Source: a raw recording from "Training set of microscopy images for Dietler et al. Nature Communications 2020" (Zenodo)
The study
The authors gathered phase-contrast images of live budding yeast (Saccharomyces cerevisiae, W303 background per the paper) to train YeaZ, a neural network that outlines cells. Per the paper's general methods, cells grew in CellASIC microfluidic chips in synthetic complete medium with glucose, galactose or raffinose, and were imaged with a 60x objective and an Orca-Flash4.0 camera.

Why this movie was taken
It is one of many gathered as segmentation examples, not to test one hypothesis. The collection mixes normally growing, cell-cycle-mutant and DNA-damaged cells; this file's genotype, sugar, treatment and any stimulus times are unknown. There is no designated control. It has one greyscale phase-contrast channel and no fluorescent marker; bright rims around cells are phase halos. It has 5 frames, inferred to be in time order; the interval, its evenness and the real start and end times are unknown. The field is 950 x 1000 pixels, about 0.108 µm per pixel (inferred), so roughly 103 x 108 µm. It is the authors' crop of a larger image, shown with one fixed contrast and no registration, so field drift is not corrected.
Question for the viewer: what, if anything, changes in the number, size, shape, position and appearance of the cells across the five frames, and do all cells behave alike?

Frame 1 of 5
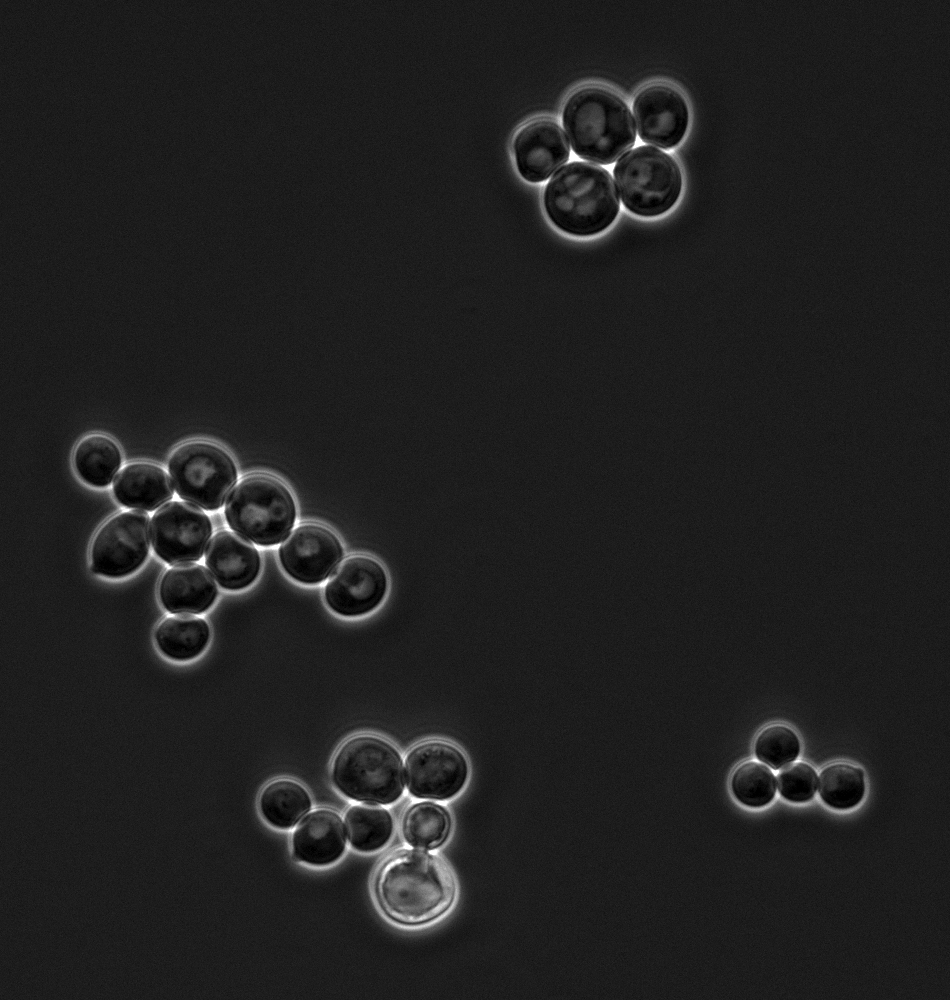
These are budding yeast growing as four small microcolonies, probably each largely a family, because daughters often stay beside their mothers after division. Each cell is a wall-bound, turgid compartment. In a normal cycle it commits to division at Start, polarises actin and secretion to one site, and pushes out a bud that receives a nucleus before septation. Phase contrast reports refractive index, so protein-rich cytoplasm looks dark and dilute vacuoles look paler. Five frames can test whether cells bud, enlarge or die, but with genotype, sugar and interval unknown, they cannot give rates or causes.

At the start I count about 27 cell bodies, and they are already unlike each other. Most are dense and intact. The largest, roughly 7–8 µm across, hold prominent, sometimes multilobed vacuoles, which suggests older or enlarged cells; the four-cell colony has small, compact cells with little visible vacuole. Small pointed projections on a few cells, including the tapered one at the edge of the largest colony, are probably emerging buds, though later growth must confirm this. Two adjoining cells in the seven-cell colony have lost the dark cytoplasm and look pale and grainy, so they are probably dead or permeabilised, although no viability dye confirms it.

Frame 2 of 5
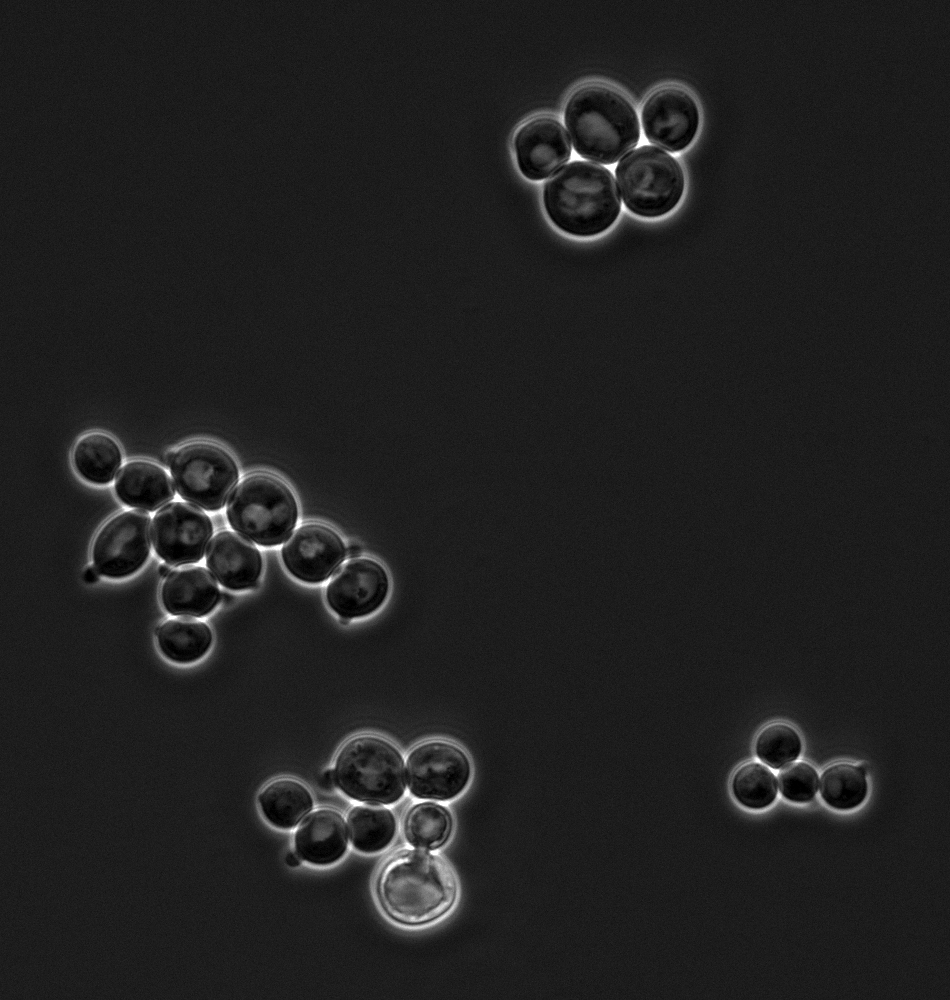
Many cells have now passed Start and are budding, which confirms the guess in frame 1: the tips on the tapered cell and on one cell of the seven-cell colony have become small dark knobs, and the one in the four-cell colony is more prominent. New knobs or points appear on several more cells in the two larger colonies, including the largest intact cell of the seven-cell colony. Mother bodies barely enlarge, as expected once Cdc42-polarised actin cables direct secretion to the bud.

Few cells had visible buds before, whereas an asynchronous, growing culture usually has many at all stages. This clustered budding therefore suggests partial synchrony, possibly release from a G1 block or a nutrient change; prolonged G1 growth could also explain the large cells.

The five-cell colony shows no clear bud, although its vacuoles have rearranged, so those cells are probably alive but lagging. The two pale cells remain unchanged, consistent with death.

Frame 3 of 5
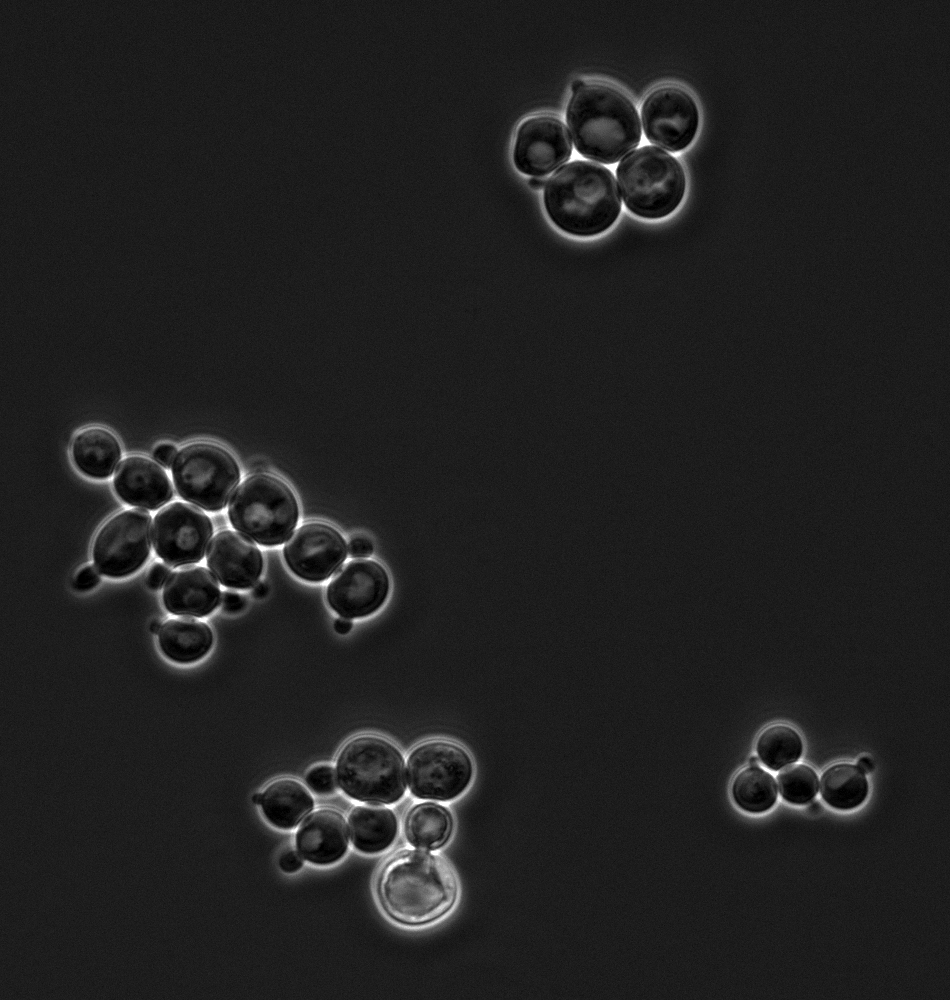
Budding has spread to all four colonies, and the earlier buds are growing. About 17 are now visible, many only 1–3 µm across. The tapered cell's bud has lengthened into a short oval, probably still in apical growth, when G1 cyclin–Cdk activity keeps secretion focused at the tip. The large seven-cell-colony mother's knob is now a substantial bud, about 3 µm long, while its small, round neighbour has only just produced one. Mothers change little in size, so visible growth is mostly in the buds.

Two cells in the five-cell colony now bud, supporting the view that they were alive and late. They are among the largest cells present, about 8 µm across, yet they bud in the same interval as cells of only 4–5 µm in the four-cell colony, where two small buds have joined the first. Size alone therefore does not set the order. This staggered first wave strengthens the case for partial synchrony, but not its cause.

Several intact cells still lack clear buds, including the large granular one in the seven-cell colony; a bud above or below focus could be missed. The two pale cells remain inert.

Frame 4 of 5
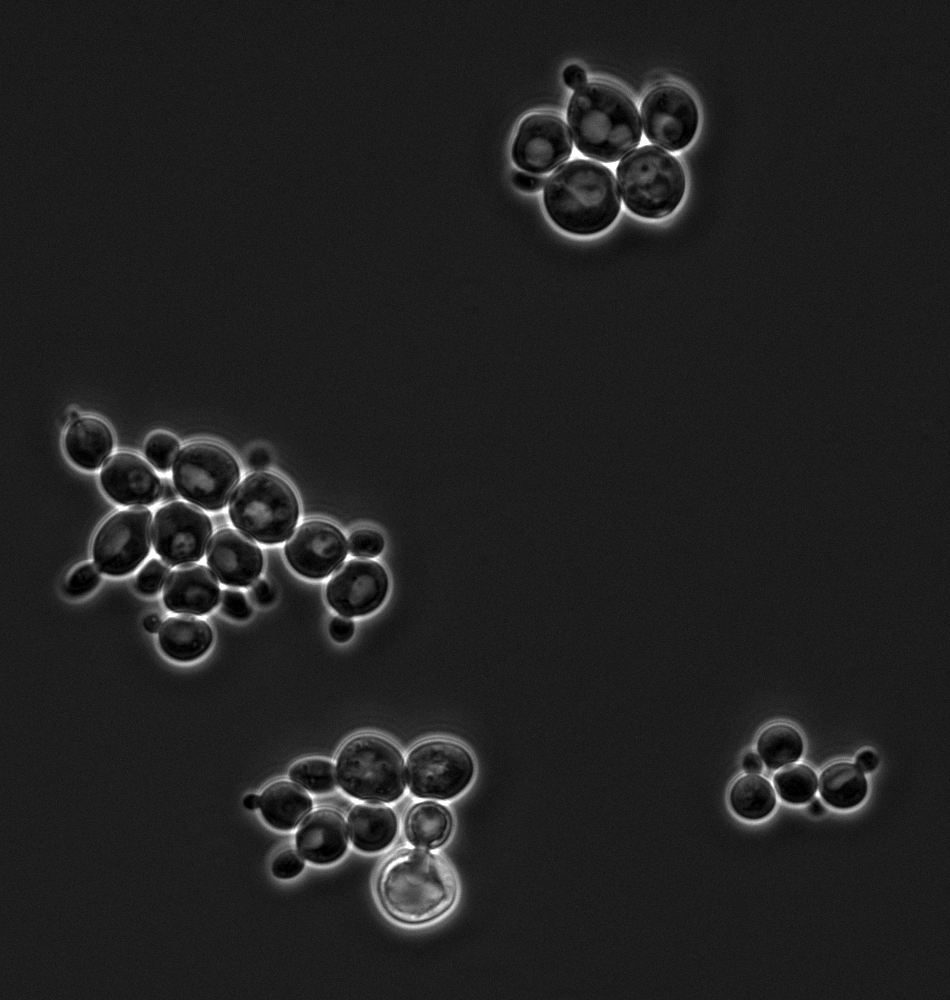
The first wave of buds is now mostly growing, with a few late starters, and about 19 are visible. Two are new in the largest colony: one on its outermost cell, and one squeezed into the gap between that cell's neighbour and the next large mother. Elsewhere in the colony, the faint blur beside a large vacuolated cell is now an unmistakable bud, supporting the caution that buds can hide out of focus.

The large seven-cell-colony mother's bud has become an oval about 5 µm long, its mottled interior perhaps reflecting inherited organelles. Budded mothers still barely enlarge, so secretion probably remains directed into buds. Some buds are round and others elongated, which could reflect different apical growth periods or confinement.

Turgor-driven bud expansion now appears to push cells apart: as a bud grows between two cells of the four-cell colony, their centres move from about 5.3 to 6.3 µm apart, and two outer cells of the largest colony move outward. In one budding five-cell-colony mother the single large vacuole has become several lobes, a small one lying near the bud neck. This may be remodelling for inheritance, since vacuoles normally enter buds while these are still small [PMC8627559].

No division is evident; the large granular cell still lacks a clear bud, and the pale pair remains inert.

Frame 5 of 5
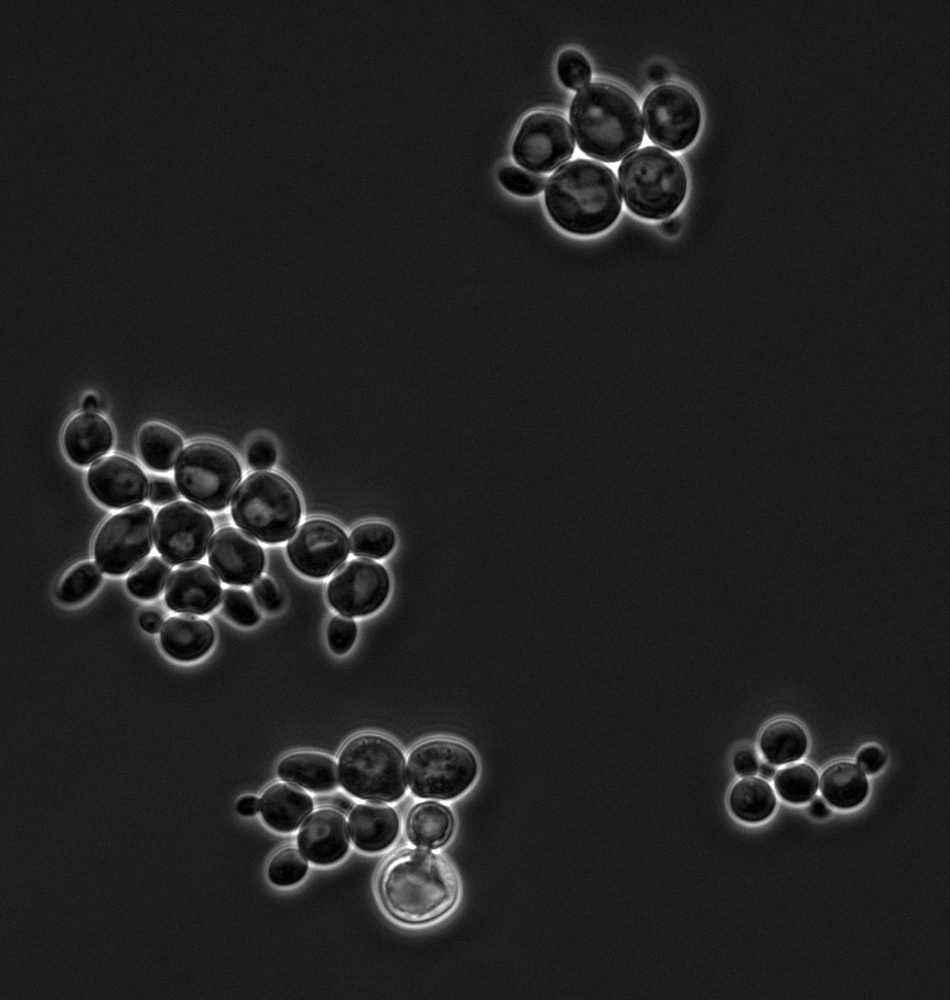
The first budding wave is nearly complete: about 23 buds now accompany the 25 intact cells, so nearly every living cell has probably passed Start. Late starters have joined. In the five-cell colony, the coarse-textured cell and a neighbour now show small buds, and new buds fill gaps in the four- and seven-cell colonies, though crowding makes some mothers uncertain.

Earlier buds keep expanding while their mothers change little. The large seven-cell-colony mother's bud is now about 6.5 µm long. Its small neighbour's later bud is also growing, from just under 2 to about 2.5 µm, so it trails in size without having stalled. A bud wedged inside the largest colony has enlarged as the adjoining cell shifted outward by about 1 µm, consistent with turgor-driven pushing.

Growth depends on budding state. Since the start, mothers that budded early have kept their diameter on average, whereas late budders have widened by about 4%. The two cells without an assignable bud, the large granular one and the smallest of the five-cell colony, have widened by about 7%, roughly a fifth in volume if they stay round. This fits cells that grow all over before Start and divert growth into the bud afterwards.

That few cells began with buds and almost all now carry one strengthens partial synchrony. No separation or second bud is evident, but septation or a later mitotic arrest cannot be judged. The pale pair still looks dead.

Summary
Budding yeast grow by committing to the cycle at Start, then using Cdc42-polarised actin and secretion to build a bud at one site while turgor expands the new wall. In frame 1, 25 intact cells and two pale, probably dead ones form four microcolonies, with only a few pointed projections. By frame 2 those tips have become knobs and more cells are budding. About 17 buds are visible in frame 3, in all four colonies, and about 19 in frame 4, where earlier buds enlarge and some cells are pushed apart. By frame 5 there are about 23 buds, the largest about 6.5 µm long. Mothers that have budded enlarge little, so most growth goes into buds, while cells that bud late or not at all keep widening by about 4–7%. This single, staggered wave suggests partial synchrony, perhaps release from a G1 block or a nutrient change. Two sibling crops that share this file's name show the same wave, so it is not peculiar to these colonies. The cause is unknown, and no division or second bud is evident. Without a known interval, these events have an order but no rate.

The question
The movie answers this clearly for visible change, but only partly for cause. The number of original cells stays at 27, while buds rise from a few tips to about 23 (frames 1–5). Early-budding mothers mostly keep their size and shape, whereas late and unbudded cells enlarge slightly; vacuoles rearrange, and some cells move aside as buds grow (frames 4–5). Cells do not behave alike. Some bud by frame 2, others only in frames 4–5, and buds reach different sizes. About two intact cells lack an assignable bud in frame 5, the large granular one and the smallest of the five-cell colony, although buds may be hidden. The pale pair shows no growth or budding. Genotype, sugar and treatment cannot be inferred.

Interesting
1. Bud size differs widely. By frame 5 the large seven-cell-colony mother's bud is about 6.5 µm long and its small neighbour's about 2.5 µm, similar to the bud on the lowest cell of the largest colony. Both small buds have roughly doubled in length since frame 3, so later starts explain part of the gap; mother biosynthetic capacity may also limit buds. Confidence is high for the difference, low for the cause. Test: time-calibrated bud volumes against mother volume, with a septin or Whi5 reporter.

2. The large granular cell widens steadily, from about 6.5 to 7.0 µm, without a clear bud, as does the smallest five-cell-colony cell. Across the field, cells that bud later enlarge more. They may still be growing before Start, or a bud may lie out of focus. Confidence is moderate for the enlargement, low for the cause. Test: z-stacks with Whi5 localisation and a DNA marker.

3. The pale pair is joined by a narrow neck, and the contents of both cells have shrunk away from the wall, so a mother and bud may have died before separating, perhaps sharing cytoplasm. Confidence is moderate for the connection, low for the history. Test: propidium iodide, a septin or cell-wall marker, and earlier imaging.

